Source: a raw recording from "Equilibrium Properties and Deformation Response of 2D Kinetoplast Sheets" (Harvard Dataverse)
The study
The authors purify kinetoplasts from the trypanosomatid Crithidia fasciculata and film them one at a time in microchannels, either at equilibrium or while an electric field drives one into a narrow constriction. A kinetoplast is the mitochondrial genome, a sheet of thousands of interlocked DNA rings. The sample is cell-free: the object is neither a cell nor a vesicle.

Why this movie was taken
It is one of ten equilibrium recordings of single kinetoplasts, collected to characterise the sheets with no field. Grey is fluorescence of the DNA dye YOYO-1 (63x/1.4 oil objective). A PDMS channel 2 µm deep holds the sheet face-on to the camera; its walls are not visible. The loading voltage was off and no stimulus is recorded. There is one panel of 10.0 x 13.8 µm, 0.0432 µm per pixel after 4x enlargement (raw 0.173 µm), so fine detail is interpolated. The 600 frames are 0.08 s apart, 0 to 47.92 s, the first 48 s of a 100 s recording. Each averages 4 raw frames, which blurs faster motion. Frames are lightly smoothed, with fixed contrast and no registration or bleach correction. Timing uses the depositors' frame rate; temperature is unknown. The recording was not chosen for what it shows and may be uneventful.

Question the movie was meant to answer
With no field applied, do the position, orientation, outline and brightness distribution of the sheet change over time, and if so how and how fast?

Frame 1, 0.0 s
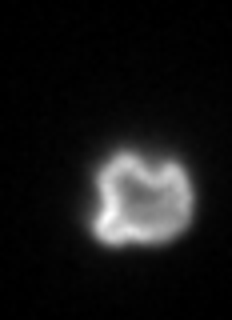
The object is a single mitochondrial genome stripped from its cell: a chain-mail sheet of DNA. In *Crithidia*, other work puts it at about 5,000 minicircles of roughly 2.5 kb, each linked to about three neighbours, plus a few dozen much larger maxicircles threaded through. Maxicircles encode respiratory-chain subunits and ribosomal RNAs, and minicircles encode guide RNAs that edit the transcripts. In the living cell, basic proteins pack this network into a small disc; once purified, it swells into a flexible, shallow bowl. With no enzymes, fuel or field, any movement should come from thermal collisions with solvent, resisted by DNA elasticity, linkage and drag near the channel walls. The recording asks how far and how fast the sheet drifts, turns and flexes.

At the start the sheet lies open, roughly 5 µm across, with a continuous rim brighter than its interior. YOYO-1 reports DNA per projected area, so the rim holds more DNA along the line of sight, either because its rings are denser or because the edge curls upward. The interior stays well above background, so it is thin membrane rather than a hole. The outline is deeply notched between two lobes and pinched near the brightest corner, where the edge is probably folded or steeply tilted. A single frame cannot separate lasting shape from passing fluctuation.

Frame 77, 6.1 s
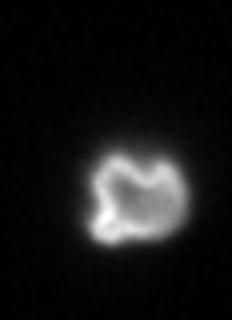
The kinetoplast is jiggling thermally around a shape that it keeps. Over these 6 s it rocks through nearly 20 degrees: by about 2.8 s the two lobes flanking the notch have come level and the side beside the bright corner slants more, by 4 s that turn is undone, and at 4.4 s the sheet has swung past its starting angle before returning. The whole sheet also wanders a few tenths of a micrometre, with reversals, and ends only about 0.3 µm from where it began. Such back-and-forth motion fits Brownian kicks damped by solvent and the nearby walls, rather than steady flow, though weak drift cannot be excluded.

The rim flexes on a scale of a second or less, so the lobes spread and close by a tenth or more and the notch varies in depth. Yet the notch, the pinch and the bright corner all survive, so the earlier question leans toward lasting shape. Probably the linked rings, and perhaps a stiffer edge, set a preferred buckled form, although a slowly relaxing fold remains possible. The rim stays brighter throughout, so DNA shows no clear redistribution.

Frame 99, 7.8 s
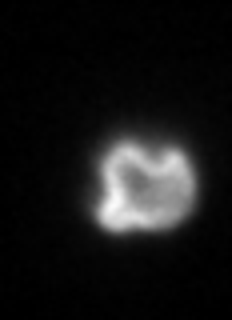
The kinetoplast rocks one way while it drifts slowly, then steps and rocks back, moving almost as one body. Until about 7.5 s its centre creeps by roughly a quarter of a micrometre while the two lobes come level, a turn of about 9 degrees. Between 7.5 and 7.8 s the sheet moves a further third of a micrometre, toward its notched side and away from the bright corner, and rotates back by about 10 degrees. Notch, lobes and bright corner travel together, so this is transport of the sheet, not reshaping of one edge. The step is about as large as one near 5 s, so it is well within what Brownian motion has already produced here. A stage jolt could shift the sheet but not turn it; a brief flow pulse remains possible.

The rim keeps flexing: the notch shallows by 6.6 to 7.0 s and deepens again, while the bright corner changes from a looped band to a compact peak and then broadens. Probably a folded or tilted edge is changing its angle to the camera, because DNA need not move between regions to cause this. The buckled shape survives the shift, strengthening the case for a persistent form.

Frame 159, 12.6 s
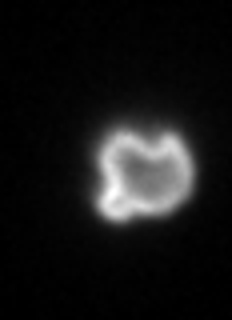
The kinetoplast is flexing and probably tipping out of the image plane while it keeps its buckled form. At 7.8 s its rounded margin, opposite the bright corner, is a broad, diffuse slope. By 9.4 s the lobes have drawn about a fifth closer around a narrower notch, and a wide band crosses that side. From 11.0 to 12.6 s the notch reopens and the margin narrows into a distinct rim around a more even interior. A shallow bowl rocking within the 2 µm channel, or its edge curling, could produce this without moving DNA between regions; a focus shift may contribute.

The brightest DNA signal at the corner weakens on one arm of the pinch by 10.2 s and returns by 11.0 s, too briefly to suggest lasting redistribution. The corner now encloses a dimmer centre, supporting a pouch-like fold over a solid clump. The sheet also rocks and wanders about half a micrometre toward its notched side, gradually this time, consistent with diffusion, though slow drift remains possible.

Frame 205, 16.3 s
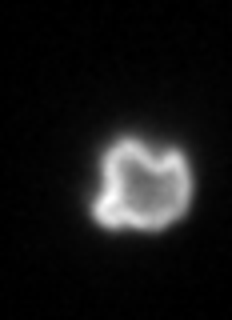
The kinetoplast turns, reverses its wander and opens and closes its rounded margin, all without losing its buckled form. Lobes and bright corner rotate together by roughly 15 degrees, mostly between 13.8 and 14.5 s, and part of the turn is undone by 16.3 s. From 14.5 s the sheet moves about 0.6 µm away from its notched side, undoing the earlier trend; this reversal favours Brownian wandering over steady drift.

By 13.8 to 14.5 s the margin opposite the corner spreads inward into a diffuse slope, and by 15.7 to 16.3 s a distinct rim is back. The area inside the outline stays the same to within about 2%, so the sheet is not stretching; the band of edge DNA is widening and narrowing inside a fixed border. Since the notch edge stays crisp, a uniform focus shift is unlikely. Probably a curled edge flattens, putting less DNA along the line of sight, then curls up again, though tilt could contribute. The corner's dim centre, clear at 13.3 s, largely fills in by 16.3 s, probably because the pouch-like fold narrows or tips.

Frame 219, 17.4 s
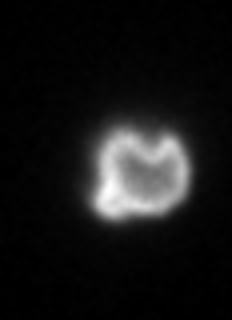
The kinetoplast moves back toward its notched side and rotates while its bright corner relaxes slightly. Over 1.1 s its centre travels roughly half a micrometre, spread over the interval and quicker in the last 0.2 s. The lobe farther from the bright corner advances more than that corner does, so the sheet also turns by about 5 to 8 degrees. This renewed reversal, only seconds after the opposite wander, is what Brownian motion of a whole sheet would give, and it further weakens the case for steady drift.

The pinch beside the corner becomes shallower, while the notch keeps about the same depth, so the fold appears to yield locally as the larger buckle holds. Probably the corner opens or tips a little without DNA leaving it. The notch edge and rounded margin both soften around 16.7 to 16.9 s and sharpen by 17.4 s; because they blur together, a small change in height or focus is plausible here, alongside edge flexing.

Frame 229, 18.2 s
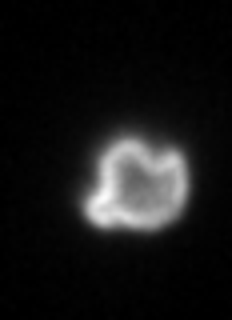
The kinetoplast reverses again, moving roughly half a micrometre away from its notched side while its corner fold tightens. Most of the travel is over by 17.8 s, and notch, lobes and margin make it together, so the sheet is carried as a body. It also rocks, with the lobe farther from the bright corner dropping back by 17.7 s, the two lobes levelling by 18.0 to 18.1 s, then tilting again by 18.2 s, a net turn of about 9 degrees that cancels the last one. Such rapid reversals of position and angle together fit thermal motion, though a brief flow could add to the translation.

The pinch that had become shallower is deep again by 18.2 s, leaving the corner as a rounder bulb on a narrower neck. The earlier yielding was therefore reversible, which favours an elastic, persistent fold over one steadily relaxing. The margin next to the corner dims and broadens, probably because its curled edge tips or flattens rather than losing DNA.

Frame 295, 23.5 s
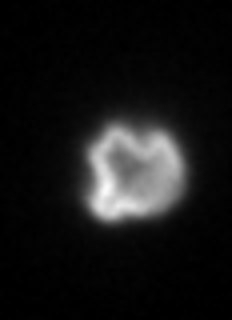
The kinetoplast rocks, loosens its corner fold and bends its edge more sharply, while the notch and bright corner persist. Its lobes swing through roughly 20 degrees, levelling near 20.9 s, easing slightly, levelling fully at 22.6 s and then tilting partly back by 23.5 s. The sheet first shifts slightly away from its notched side, then about 0.5 µm sideways between 20.9 and 21.8 s, then about 0.7 µm toward the notched side by 23.5 s, again without a consistent direction.

The side between the bright corner and its nearer lobe starts as a smooth arc, bows inward by 20.9 s, then kinks into a distinct shoulder by 22.6 s that remains at 23.5 s. A softer version of this shoulder was present near 3 and 9.4 s, so the edge is probably returning to a favoured bend. Meanwhile the corner broadens from a necked bulb, so strain is probably shared along this flexible edge as the fold opens.

The margin opposite the corner spreads into a broad slope at 22.6 s, while the kinked side stays crisp. Local uncurling or tilt of the bowl explains this better than uniform defocus or DNA redistribution.

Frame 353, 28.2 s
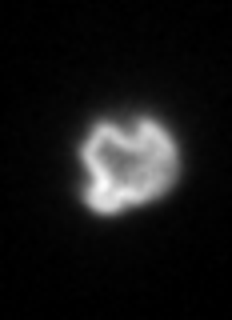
The kinetoplast is cycling through bends it has shown before, with its fastest turn so far near the end. Its lobes come close to level at 24.3 s and tilt back by 25.0 to 26.2 s; then the sheet swings about 27 degrees between 26.2 and 26.9 s, past level, and gives part of this back by 28.2 s. As it turns it moves roughly 0.6 µm toward its kinked side by 27.4 s. Its centre had made no net progress by 25.8 s. Long quiet stretches broken by larger steps are expected of Brownian motion, though slight flow could add.

The shoulder that was sharp at 23.5 s is nearly smoothed away by 25.0 s and returns by 26.6 s, so it is a reversible flexure rather than a lasting fold. The corner also regains its neck by 27.4 s, again suggesting elastic recoil.

Near 27 s the rounded margin briefly forms a distinct rim and the corner shows a dimmer centre; at 28.2 s the margin is broad and the corner filled. Tilt of the whole bowl could link these changes, but so far the two come and go largely independently, so separate local bending fits as well.

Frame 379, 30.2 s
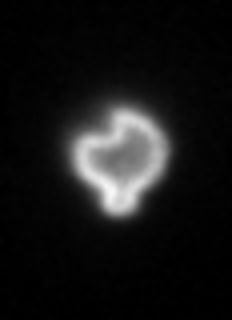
The kinetoplast makes its largest net rotation so far, a little over 30 degrees in 2 s, while its rounded margin draws in to a narrow rim. Most of the turn falls between 28.9 and 29.5 s, and the lobe pair and bright corner swing by similar angles, so the sheet itself rotates. Its centre ends only about 0.4 µm away, so this is mainly spinning rather than transport. A thermal turn this quick is large for a sheet of this size but plausible as a rare kick; local flow or wall contact could contribute.

The margin opposite the corner is a broad slope until about 29.2 s. By 30.2 s its inner width has roughly halved, to about 0.4 µm, and its edge is brighter, while the rims at the notch and along the shoulder side look much the same. A focus change would alter those edges too, so this stretch of edge has probably curled up or steepened locally, stacking its DNA along the line of sight. The corner opens into a small pouch with a neck and slightly dimmer centre over the same time, so its brightness probably comes largely from edges held close together, not extra DNA. The shoulder also rounds off, and the notch becomes a step.

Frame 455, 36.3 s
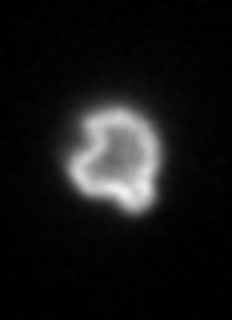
The kinetoplast keeps the narrow rim it has just formed while it continues to turn and wander. The rounded margin stays a distinct rim throughout these 6 s, widening a little near 32 s and sharpest from 33 to 36 s, so this is a lasting change of state rather than another brief flicker. The pouch keeps a dimmer centre too, clearest near 32 s and fainter at 33 to 35 s. Because the two do not rise and fall together, local curling of each stretch of edge seems likelier than tilt of the whole bowl, although both settled into new forms at about the same time.

The sheet rotates a net 30 degrees or so, mostly by 32.2 s, partly turns back by 33.3 s, then swings about 15 degrees further within half a second near 35.5 s. Its centre moves roughly 0.7 µm away from the bright corner by 33.3 s, when it is 2.7 µm from where the recording began, then about 0.9 µm back, mostly between 34.3 and 35.3 s. This out-and-back path again fits Brownian motion, although the quick return could include a flow pulse.

The step beside the lobes reopens into a notch, and the shoulder between the corner and nearer lobe sharpens by 32.2 s and eases by 35.3 s. The once symmetric pouch leans to one side, so the edge probably flexes around a persistent fold.

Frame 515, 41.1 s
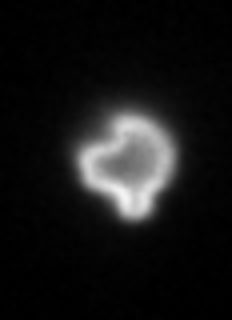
The kinetoplast is rocking its way through a net turn while its corner keeps a clear pouch. It swings clockwise by 37.9 s, partly back by 38.7 s, forward by 39.5 s, back at 40.3 s and forward again by 41.1 s. Such reversals fit rotational Brownian motion better than steady spinning. The sheet also wanders about 0.5 µm away from its notched side, almost all of it after 39.5 s.

The lobe pair turns about 27 degrees and the bright corner about 20, so most of this is rotation of the whole sheet; the few degrees between them could be slight bending of the notched edge, but are close to what the blur can resolve. The notch alternates between an open slope and a sharper step as the sheet rocks.

The leaning corner becomes nearly symmetric by 41.1 s, with two bright arms either side of a dimmer centre. This supports paired edges around a pouch rather than a solid DNA clump. The shoulder beside it straightens again, consistent with reversible flexing around a persistent fold.

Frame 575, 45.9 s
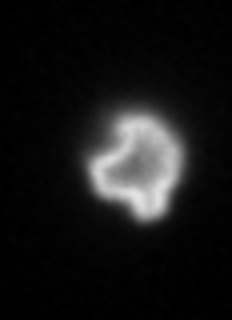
The kinetoplast gives back all of its recent turn, peaking near 44.3 s at the largest angle of the recording so far, then returns most of the way. Lobes and pouch swing counterclockwise together by nearly 30 degrees, about half of it by 41.9 s, and by 45.9 s the sheet has recovered more than half. Because notched edge and pouch turn by matching amounts, this is rotation of the whole sheet, and its reversal supports thermal rocking over sustained spin. The centre shifts by only a few tenths of a micrometre in all, so the sheet is turning almost in place.

At 41.9 s the shoulder beside the pouch is back. By 44.3 s the pouch has shortened into a sideways-leaning corner with a shallower neck on its far side, then regains two arms and a dimmer centre by 45.9 s. Probably the edge around the fold flexes elastically without losing its linked form. The rounded margin is somewhat wider than it was at 36 s but still a distinct rim, and the pouch stays clear beside it, which again favours local curling over whole-bowl tilt.

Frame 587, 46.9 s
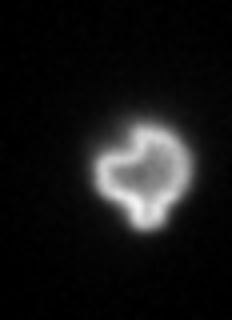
The kinetoplast rocks back into its clockwise turn and moves away from its notched side while its rounded margin tightens slightly. It starts clockwise by 46.2 s, slips back at 46.4 s, then turns again, so that by 46.9 s the lobe pair has swung a net 15 degrees or so and the pouch slightly less. Its centre travels roughly half a micrometre, mostly after 46.2 s. The hesitation within one second fits thermal kicks rather than driven spin, though slight flow could add to the translation.

The lobe farther from the pouch briefly overhangs the notch at 46.4 s, then opens to a square step, while the shoulder beside the pouch straightens and the pouch becomes more upright and symmetric. The margin opposite, already a distinct rim, narrows only a little, and the pouch keeps its two arms and dimmer centre throughout. The pouch can therefore reorient with little change in the margin, as expected if each stretch of edge bends locally while DNA linkage preserves the fold.

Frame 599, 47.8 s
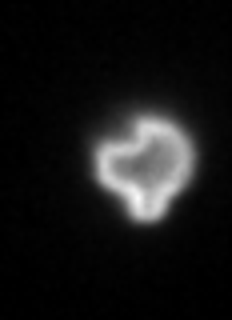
The kinetoplast drifts back toward its notched side with little net rotation, carrying its buckled form almost intact to the end of these 48 s. Lobes and pouch move together by roughly 0.3 to 0.4 µm, reversing part of the last displacement, while a smaller sideways excursion by 47.5 s is undone by 47.8 s. Such reversals again suit Brownian motion, with slight flow still possible.

The pouch's flanks flex between tapered and more parallel, ending as a funnel with its two arms and dimmer centre preserved. The arm on the shoulder side repeatedly gains a brighter peak, probably as that strip of edge steepens or folds, stacking DNA along the line of sight. The rounded margin broadens slightly but remains the distinct rim it became near 30 s.

Across the recording, the sheet rocks and bends within seconds or less, yet notch and fold outlast every excursion. The linked rings therefore probably hold a persistent elastic buckle. Within that buckle the margin and pouch changed form once, near 30 s, and had not changed back after 18 s, so slower switching or relaxation is also at work.

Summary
A kinetoplast is a chain-mail sheet of linked DNA rings. Without cell, enzymes or field, thermal kicks move it, while DNA elasticity, linkage and drag resist. The sheet, just under 5 µm across, wanders and rocks throughout: in one second it typically moves 0.3 µm and turns 9 degrees. Until 26 s it rocks within about 25 degrees. It then turns counterclockwise in bursts, including about 27 degrees at 26.2 to 26.9 s and about 20 degrees at 28.9 to 29.5 s, reaching 86 degrees at 44 s before falling back to about 50 at the end. Its centre is farthest from the start at 33 s (2.7 µm) and ends 1.5 µm away. The notch flexes but never disappears. The main change of form comes between 29 and 31 s: the rounded margin, a broad slope that only briefly tightened before, draws into a narrow rim and stays so. The corner fold changes over about the same time, from a mostly filled, pinched bulb to a pouch with two arms and a dimmer centre. The buckle persists, but one part of it switches form.

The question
The movie largely answers it. Position, orientation and outline all change without a field. Mean squared displacement grows in proportion to time, giving roughly 0.02 µm²/s, and mean squared rotation does so up to several seconds, giving about 0.013 rad²/s. Steps follow the spread expected of diffusion, their directions are uncorrelated and no net drift is detectable, so Brownian motion accounts for the wandering without flow pulses or stage jolts. Two other sheets recorded the same way diffuse at similar rates and also keep a notch for 48 s. The lobes and corner hold a fixed angle to each other to within a few degrees, so the sheet turns as one body while its edges flex within about a second. Total DNA signal changes by only about 3%. The margin's brightness rises by about a tenth at 30 s, but movement of DNA between regions is not demonstrated. One sheet for 48 s makes the long-time rates approximate, and there is no height information.

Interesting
1. The margin and corner switch form near 30 s and have not reverted 18 s later, while the rims at the notch and shoulder do not change. That argues against a focus shift or simple tilt of the whole bowl and for local curling of the edge. The sheet may flip between buckled states, or relax slowly; the large turn just beforehand may be coincidence. I am confident of the change, unsure of the cause. The remaining 52 s of the recording would show whether it reverses.

2. The DNA signal is brightest along the same arm of the corner in nearly every frame, despite the reshaping. This could be a lasting fold or a patch of dense rings. In other work on *Crithidia* networks, maxicircles are enriched at the periphery, and in simulations such a border buckles the sheet (PMC12604670), so a maxicircle-rich edge is a reasonable guess for both rim and buckle. Confidence is high for the persistence, low for any composition. Three-dimensional imaging with maxicircle-specific labels would separate these.

3. After the switch, margin width and pouch depth do not rise and fall together. The edge may therefore bend softly in separate stretches around a fixed buckle. Confidence is moderate, since tilt could mimic this. Contour correlations, with altered salt or partial ring cutting, would test it.

